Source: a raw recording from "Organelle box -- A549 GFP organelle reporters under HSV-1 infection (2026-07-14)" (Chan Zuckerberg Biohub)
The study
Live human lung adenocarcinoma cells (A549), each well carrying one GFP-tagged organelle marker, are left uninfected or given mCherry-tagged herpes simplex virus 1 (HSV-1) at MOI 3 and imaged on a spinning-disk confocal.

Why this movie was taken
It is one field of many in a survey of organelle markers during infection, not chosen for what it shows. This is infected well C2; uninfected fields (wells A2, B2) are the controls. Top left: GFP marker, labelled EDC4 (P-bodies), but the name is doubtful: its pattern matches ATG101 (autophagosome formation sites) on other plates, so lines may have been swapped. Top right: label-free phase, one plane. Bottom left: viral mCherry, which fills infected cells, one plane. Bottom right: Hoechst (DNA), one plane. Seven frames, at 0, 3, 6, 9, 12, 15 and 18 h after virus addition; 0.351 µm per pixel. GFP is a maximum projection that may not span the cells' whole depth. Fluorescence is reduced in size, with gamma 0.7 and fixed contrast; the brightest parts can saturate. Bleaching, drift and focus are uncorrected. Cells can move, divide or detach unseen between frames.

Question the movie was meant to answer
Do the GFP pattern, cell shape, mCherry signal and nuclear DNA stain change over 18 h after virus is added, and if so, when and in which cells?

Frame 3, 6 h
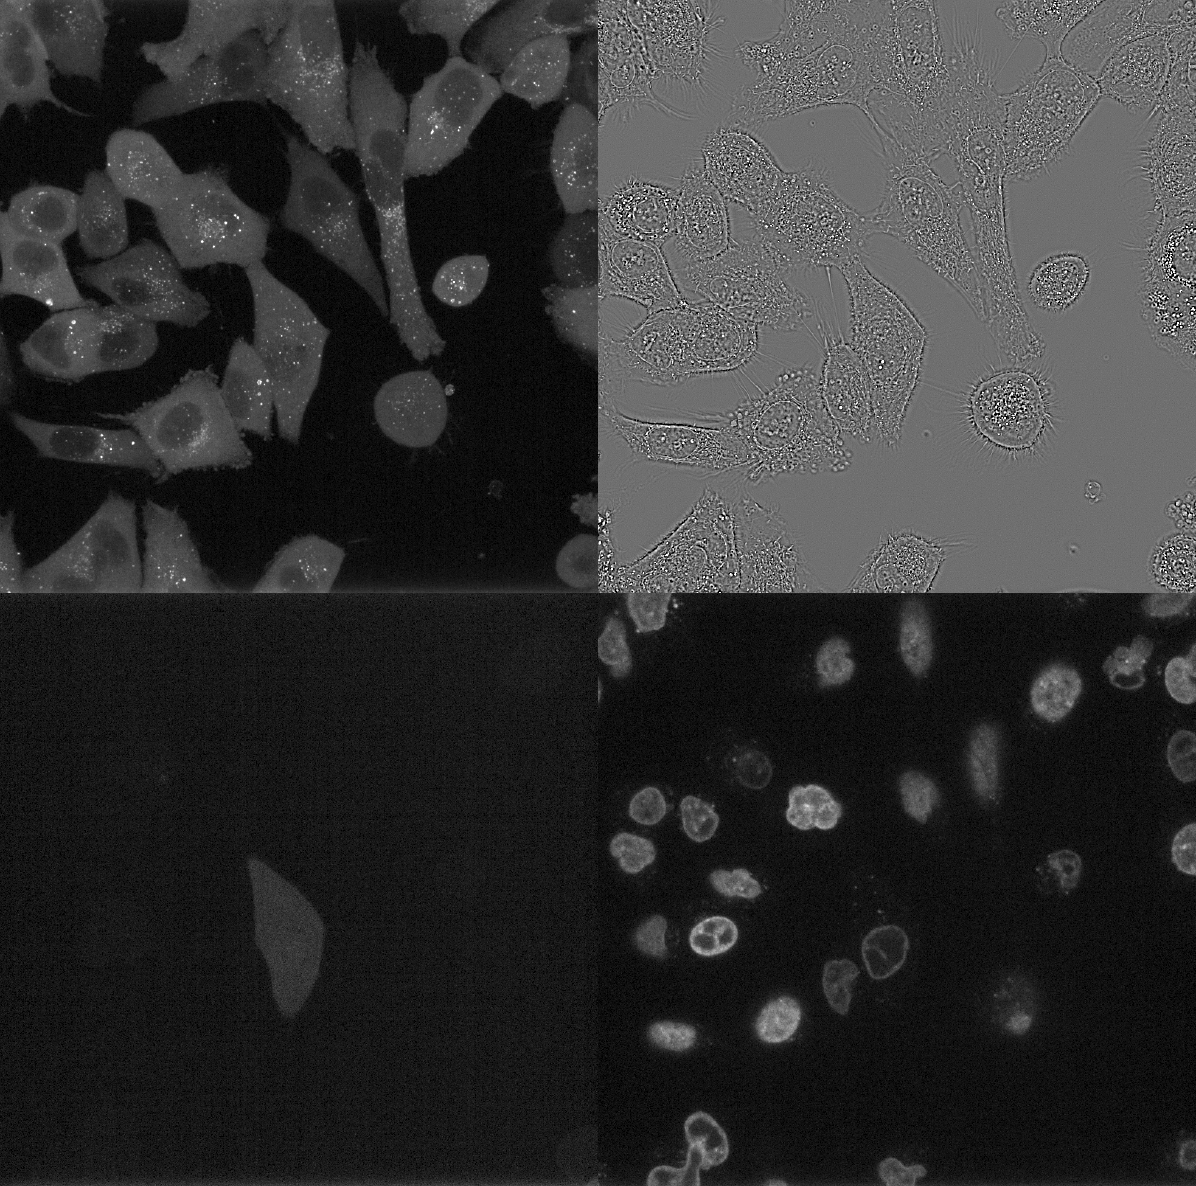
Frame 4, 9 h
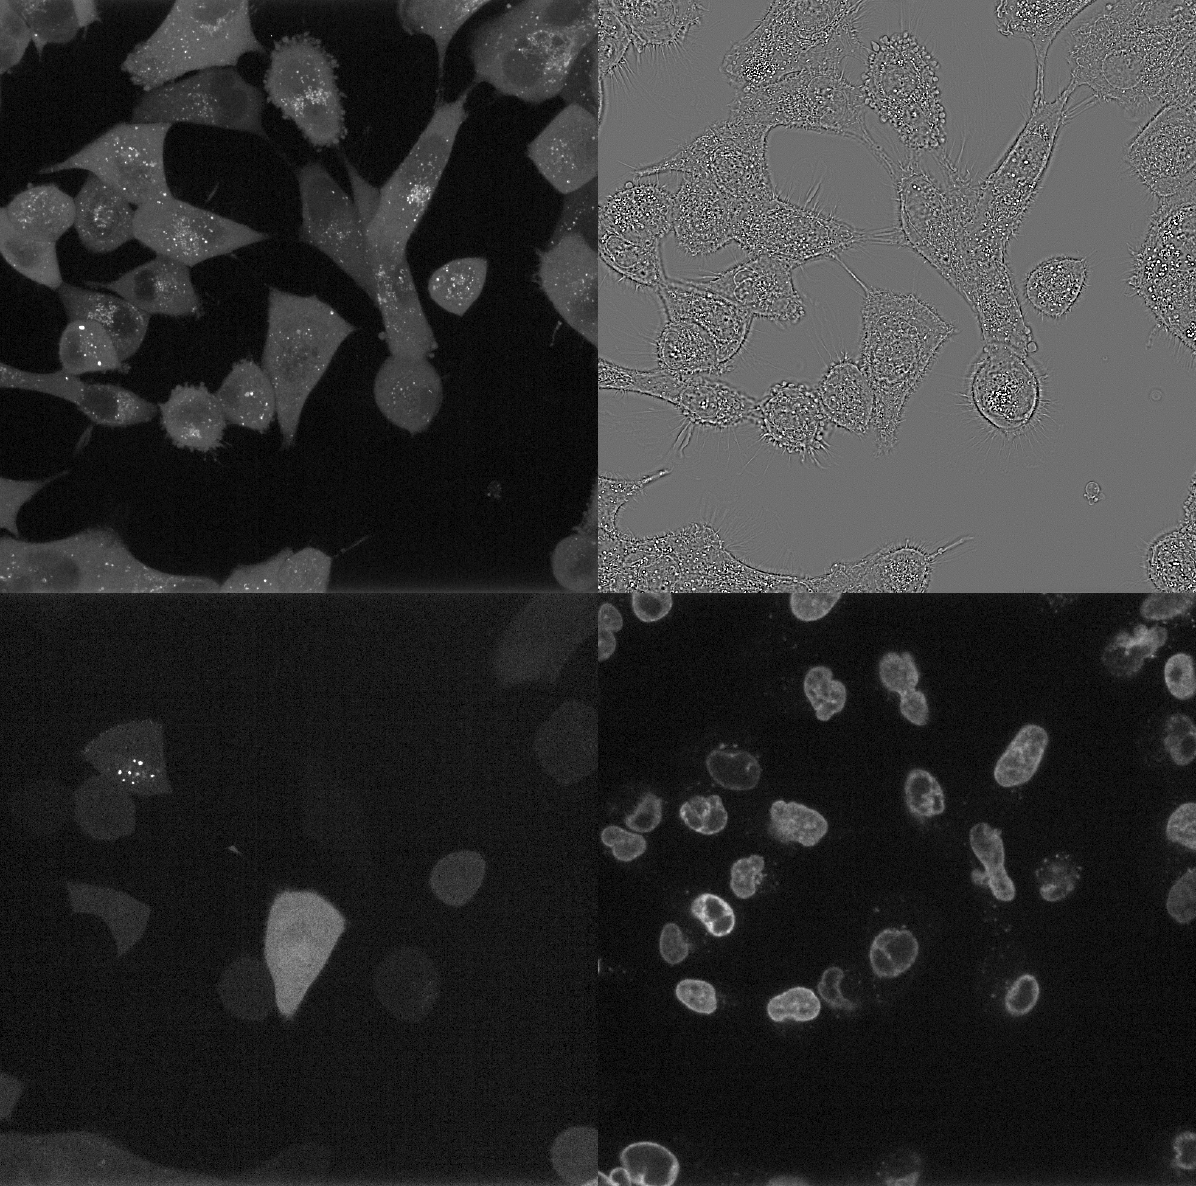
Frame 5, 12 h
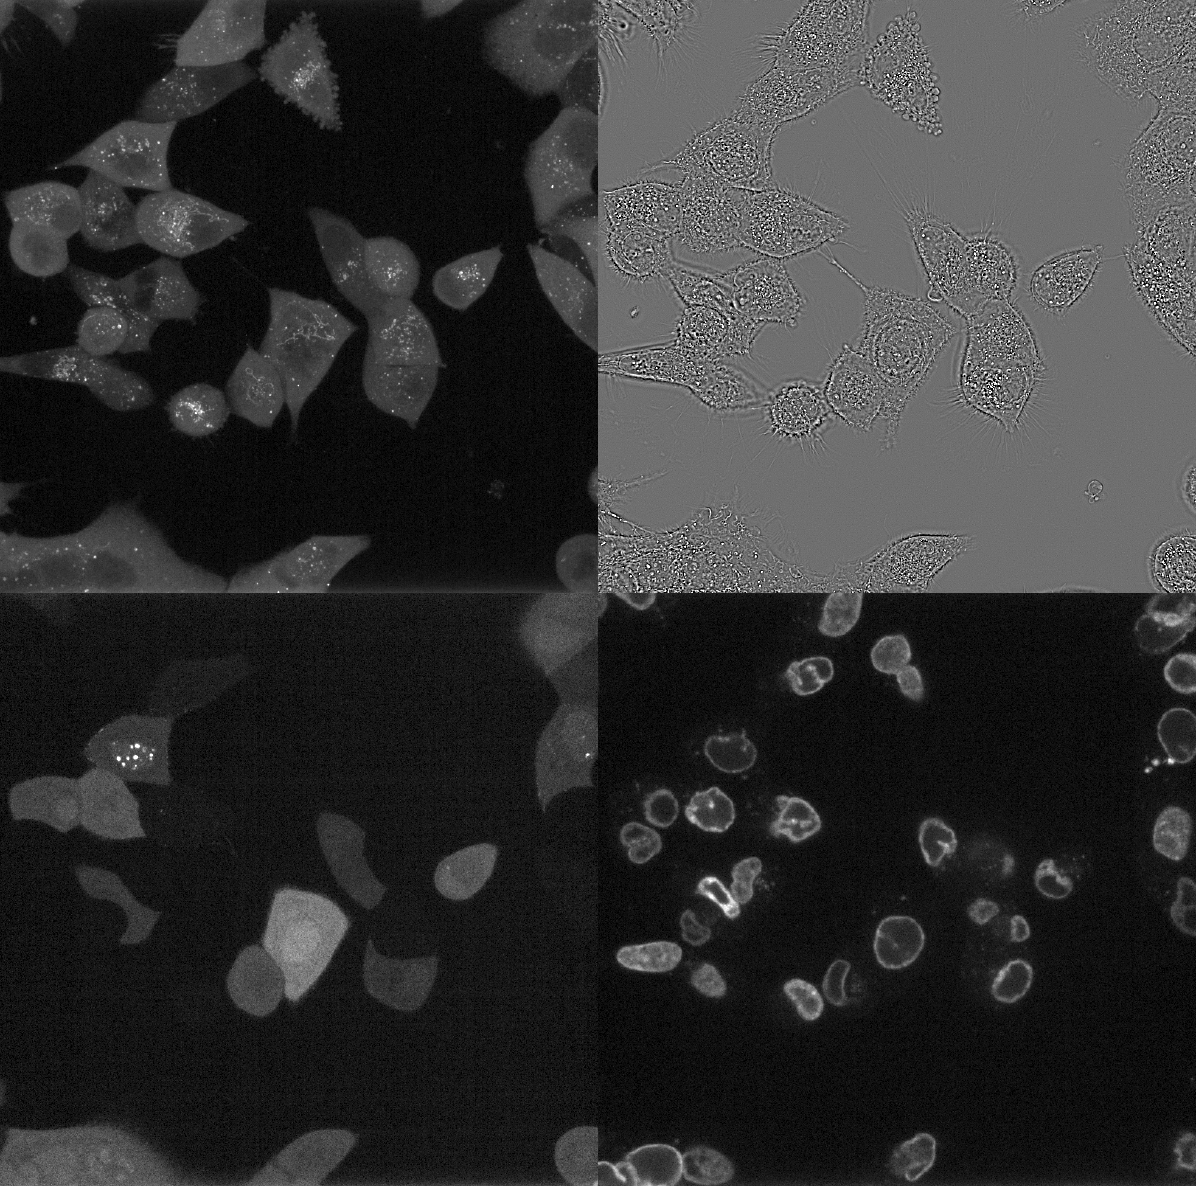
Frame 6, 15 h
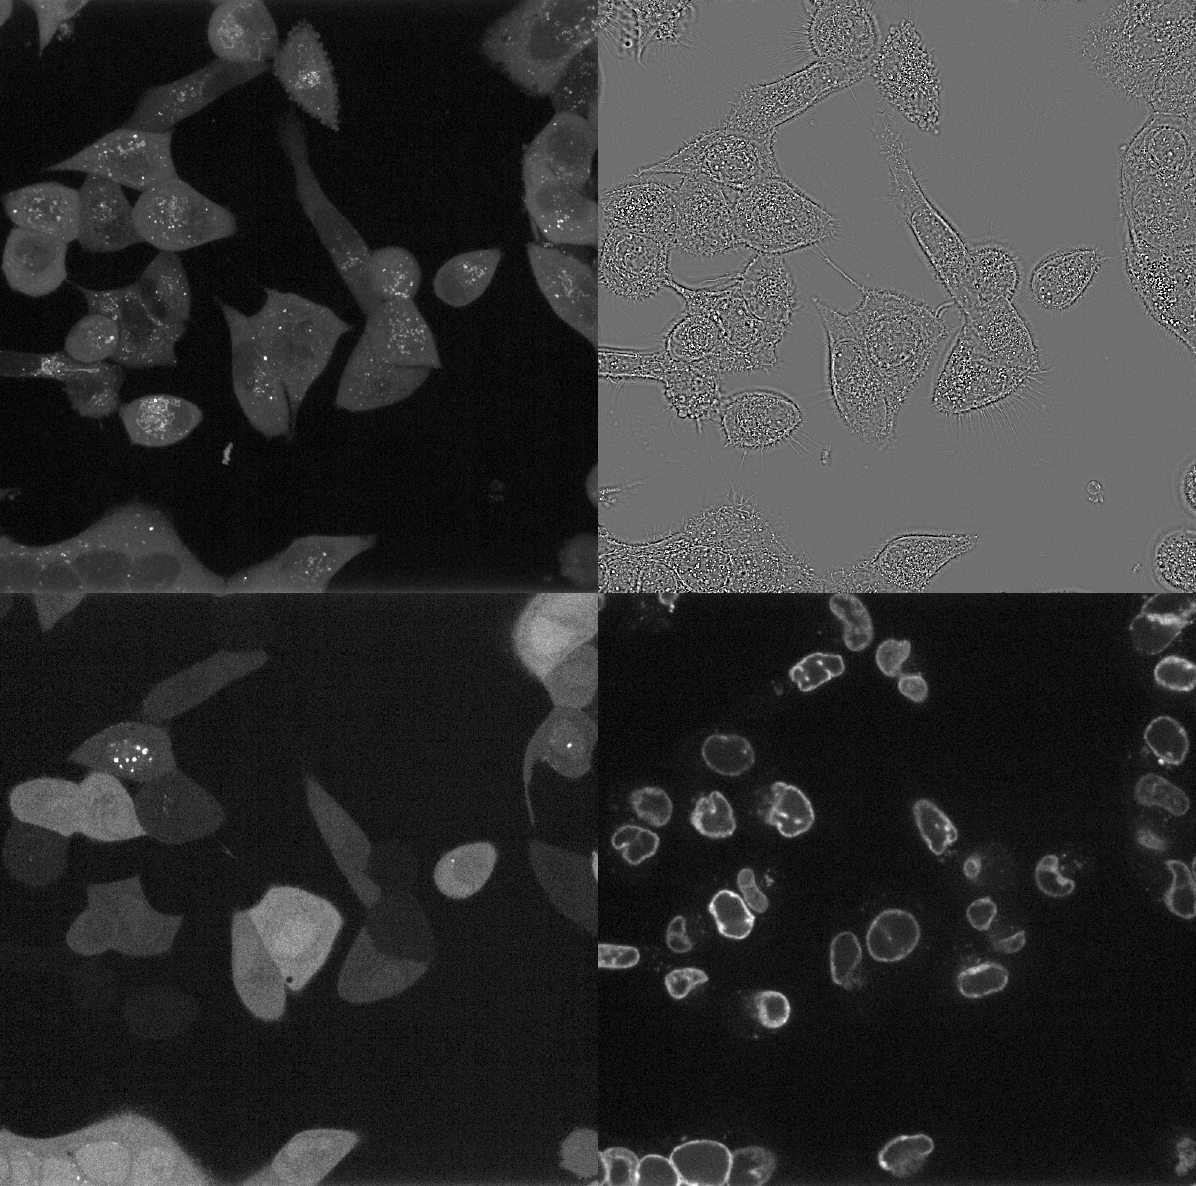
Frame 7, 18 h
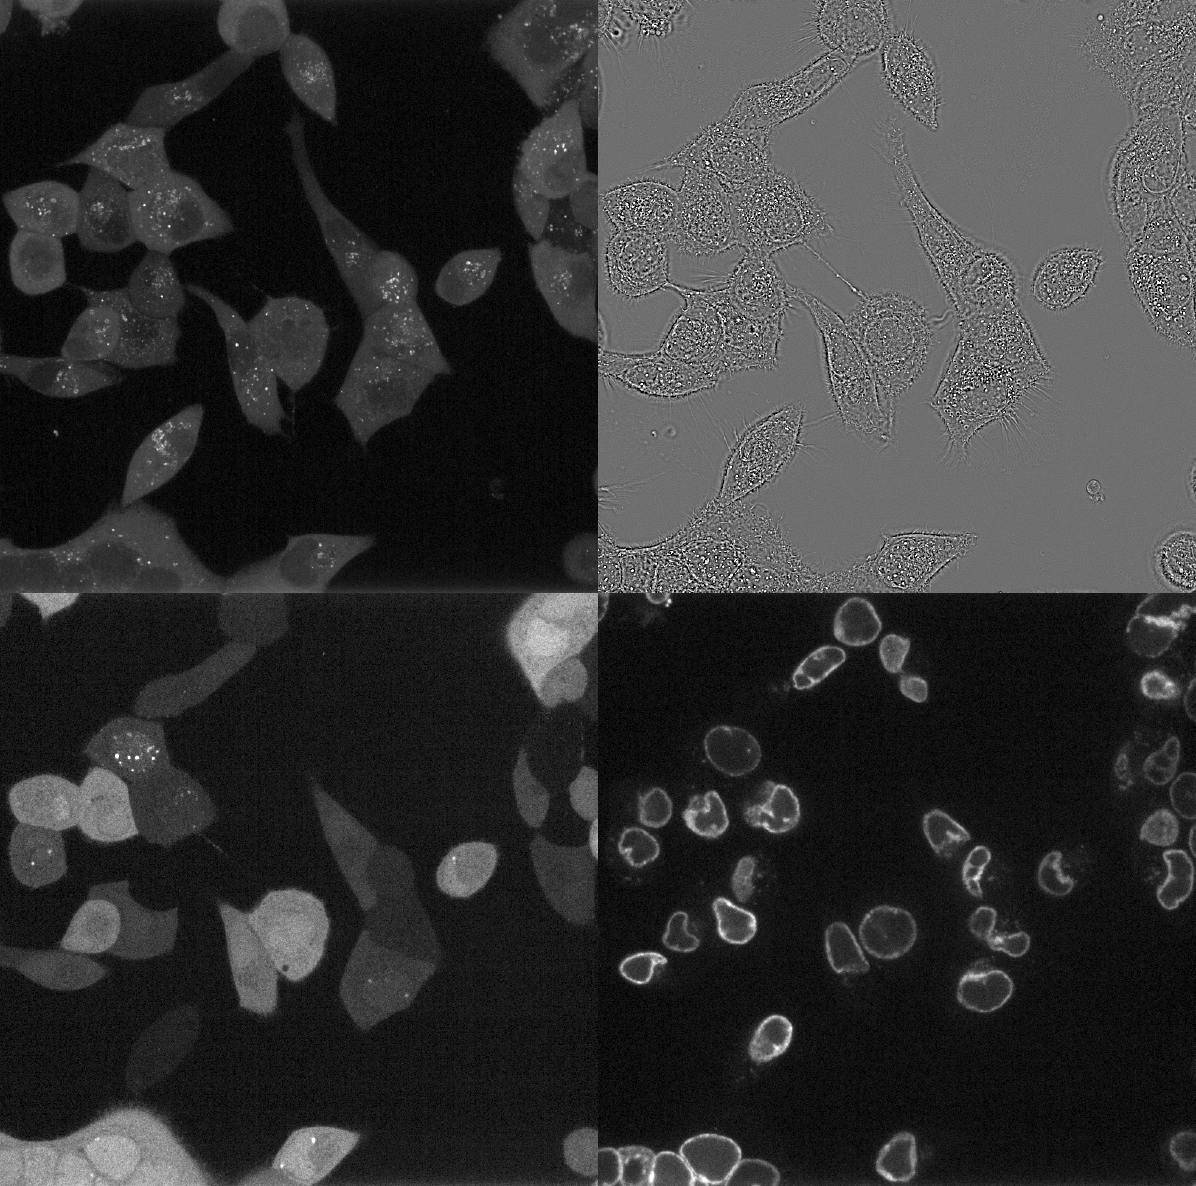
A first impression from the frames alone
Intense intranuclear mCherry spots persist for 9 h in a cell with only modest diffuse mCherry. Seen: the spots are bright at 9 h, become more numerous by 12 h, stay within the rimmed nucleus to 18 h, and accompany nuclear swelling of about a quarter. Most positive cells are diffuse, with smaller spots only late. Inference: the reporter may be concentrating at replication or capsid-assembly sites, or aggregating. The mismatch between bright spots and low diffuse signal suggests this infection is in a different state from its neighbours, not simply further along.

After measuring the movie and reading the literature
Bright viral spots inside some infected nuclei
In one cell infected with a red-labelled cold-sore virus, bright red spots were present inside the nucleus at 9 hours and lasted to 18 hours; spots also occur in the nuclei of other infected cells but not uninfected ones, and are probably clumps of labelled viral protein, though the label's identity is not known.

What counts against the reading comes first. The tests that would identify the spots (which protein carries mCherry, capsid and replication-protein stains, z-stacks, FRAP, mCherry without virus) cannot be run here, so cause and mechanism are untested. Spot layout is not generally retained: 7 of 12 testable nucleus-intervals failed. My automatic 22 of 96 spotted nuclei fell to at most 17 on inspection.

What is seen is solid. In the target cell, spots are absent at 0-6 h and present at 9 h. Nearly all spot pixels lie within the Hoechst outline (154/154 at 9 h, 203/216 at 18 h). They do not follow GFP; Hoechst is raised at them only at 18 h. About eight are bright throughout; later additions are mostly dim, and total signal falls by 18 h. The nucleus enlarges 22%, all between 15 and 18 h.

The cell is not unique. All three other infected movies show nuclear spots and two uninfected movies show none. About six nuclei have several compact bright foci like this one, by eye. Nor is it a weak expresser: its diffuse nuclear signal ranks second of nine positive nuclei at 9 h and 12th of 26 at 18 h, and spotted and unspotted nuclei overlap (p=0.13). A separate infection state is therefore not supported, although the target's diffuse signal plateaus.

The likeliest cause, an inference, is aggregation of a tagged viral structural protein in the swollen, DNA-poor nucleus. Fluorescent VP26 makes such bodies in a cell- and time-dependent fraction of nuclei, many without capsids (PMC3432071, opened). The mainly diffuse label, and the report that monomeric red tags aggregate least, weigh against VP26; free-mCherry clumping remains possible.

What may be left as new is narrow. In the target the layout was kept over 3 of 3 steps (p=0.016 each), and in both nuclei of one other cell over one step, but in none of three intervals in well D2. Between 15 and 18 h the target's spots spread 1.12-1.13-fold as its nucleus grew 1.12-fold linearly: one interval, one nucleus.

Could the processing make this? mCherry and Hoechst are single slices, so a spot could lie just above or below the nucleus, and focus change could create apparent fading, appearance or swelling. Gamma and fixed contrast saturate spot centres, so brightness is a lower bound. Reduced size hides small spots. Sampling every 3 h leaves paths unseen. None of these would create spots in infected wells only. The GFP maximum projection affects only the GFP comparison.

Overall: a confirmed observation of a known kind of behaviour.

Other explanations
1) Free mCherry self-aggregating without a viral structure: about 15%. For: diffuse fill in most cells. Against: chiefly nuclear foci, absent from many brighter cells, and puncta at cell edges in some. Not testable here (no mCherry-only control).
2) Replication-compartment or other nuclear bodies recruiting the label: about 15%. For: Hoechst-poor interior. Against: compact spots that do not fill the interior. Not testable (no ICP8 stain).
3) A distinct or stalled infection state, as the reader proposed (an add-on, not exclusive): about 15%. For: the target's diffuse signal plateaus after 12 h. Against: rank 2 of 9 at 9 h; no population link.
4) Artefact such as bleed-through, hot pixels, debris: under 3% for the spots. Focus or z change could, however, explain the fading, spot gain or loss, and part of the 18 h swelling.

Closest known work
Nearest: PMC3432071 (opened). HSV-1 with fluorescent VP26 forms bright nuclear aggregates whose frequency depends on tag, cell type and time (GFP-VP26: 25% of nuclei at 6 h, 70% at 10 h; wild type first at 12 h); many contain capsid proteins but no capsids, and no ICP8. Same: compact nuclear foci, cell-to-cell variation, time dependence. Differs: Vero, RPE and other cells, fixed counts, known fusion. Left as new: only the following of spot positions in a live A549 cell.
PMC8673650 (opened): VP26-mCherry with Hoechst, spinning disk, Vero; capsids in the chromatin-empty interior, some immobile over 40 s; single capsids rather than micron-scale bodies over hours.
PMC12262588 (opened, passages): HSV-1 makes the nucleus more fluid and replication compartments coalesce; nuclear volume rises; different bodies.
PMC7948757 (opened, passages): HSV-1 live reporters at MOI 3, cells vary in stage; no such foci in the passages read.
PMC3116869 (abstract only): VP26-mRFP of pseudorabies virus accumulates in nuclei. PMC2913958 (abstract only): mutated VP26, capsid aggregates in the nucleus.

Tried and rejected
Spots as a mark of low diffuse expression: no association. Diffuse level v brightest nuclear excess: positive Spearman 0.35-0.79, confounded by noise rising with brightness. Layout retention as a general property: 5 of 12; an earlier hand-picked test passed 2 of 3 in C_2_1, failing at 3/8. Direct 9-18 h matching: failed. First estimate of 23% spotted nuclei: too high after looking at crops. Nuclear area at 0-6 h: not reliably segmented. Bleed-through: rejected, apart from raised Hoechst at the spots at 18 h. Not run because the data do not allow it: z position, fusion identity, FRAP, ICP8/VP5 stain, mCherry-only control.

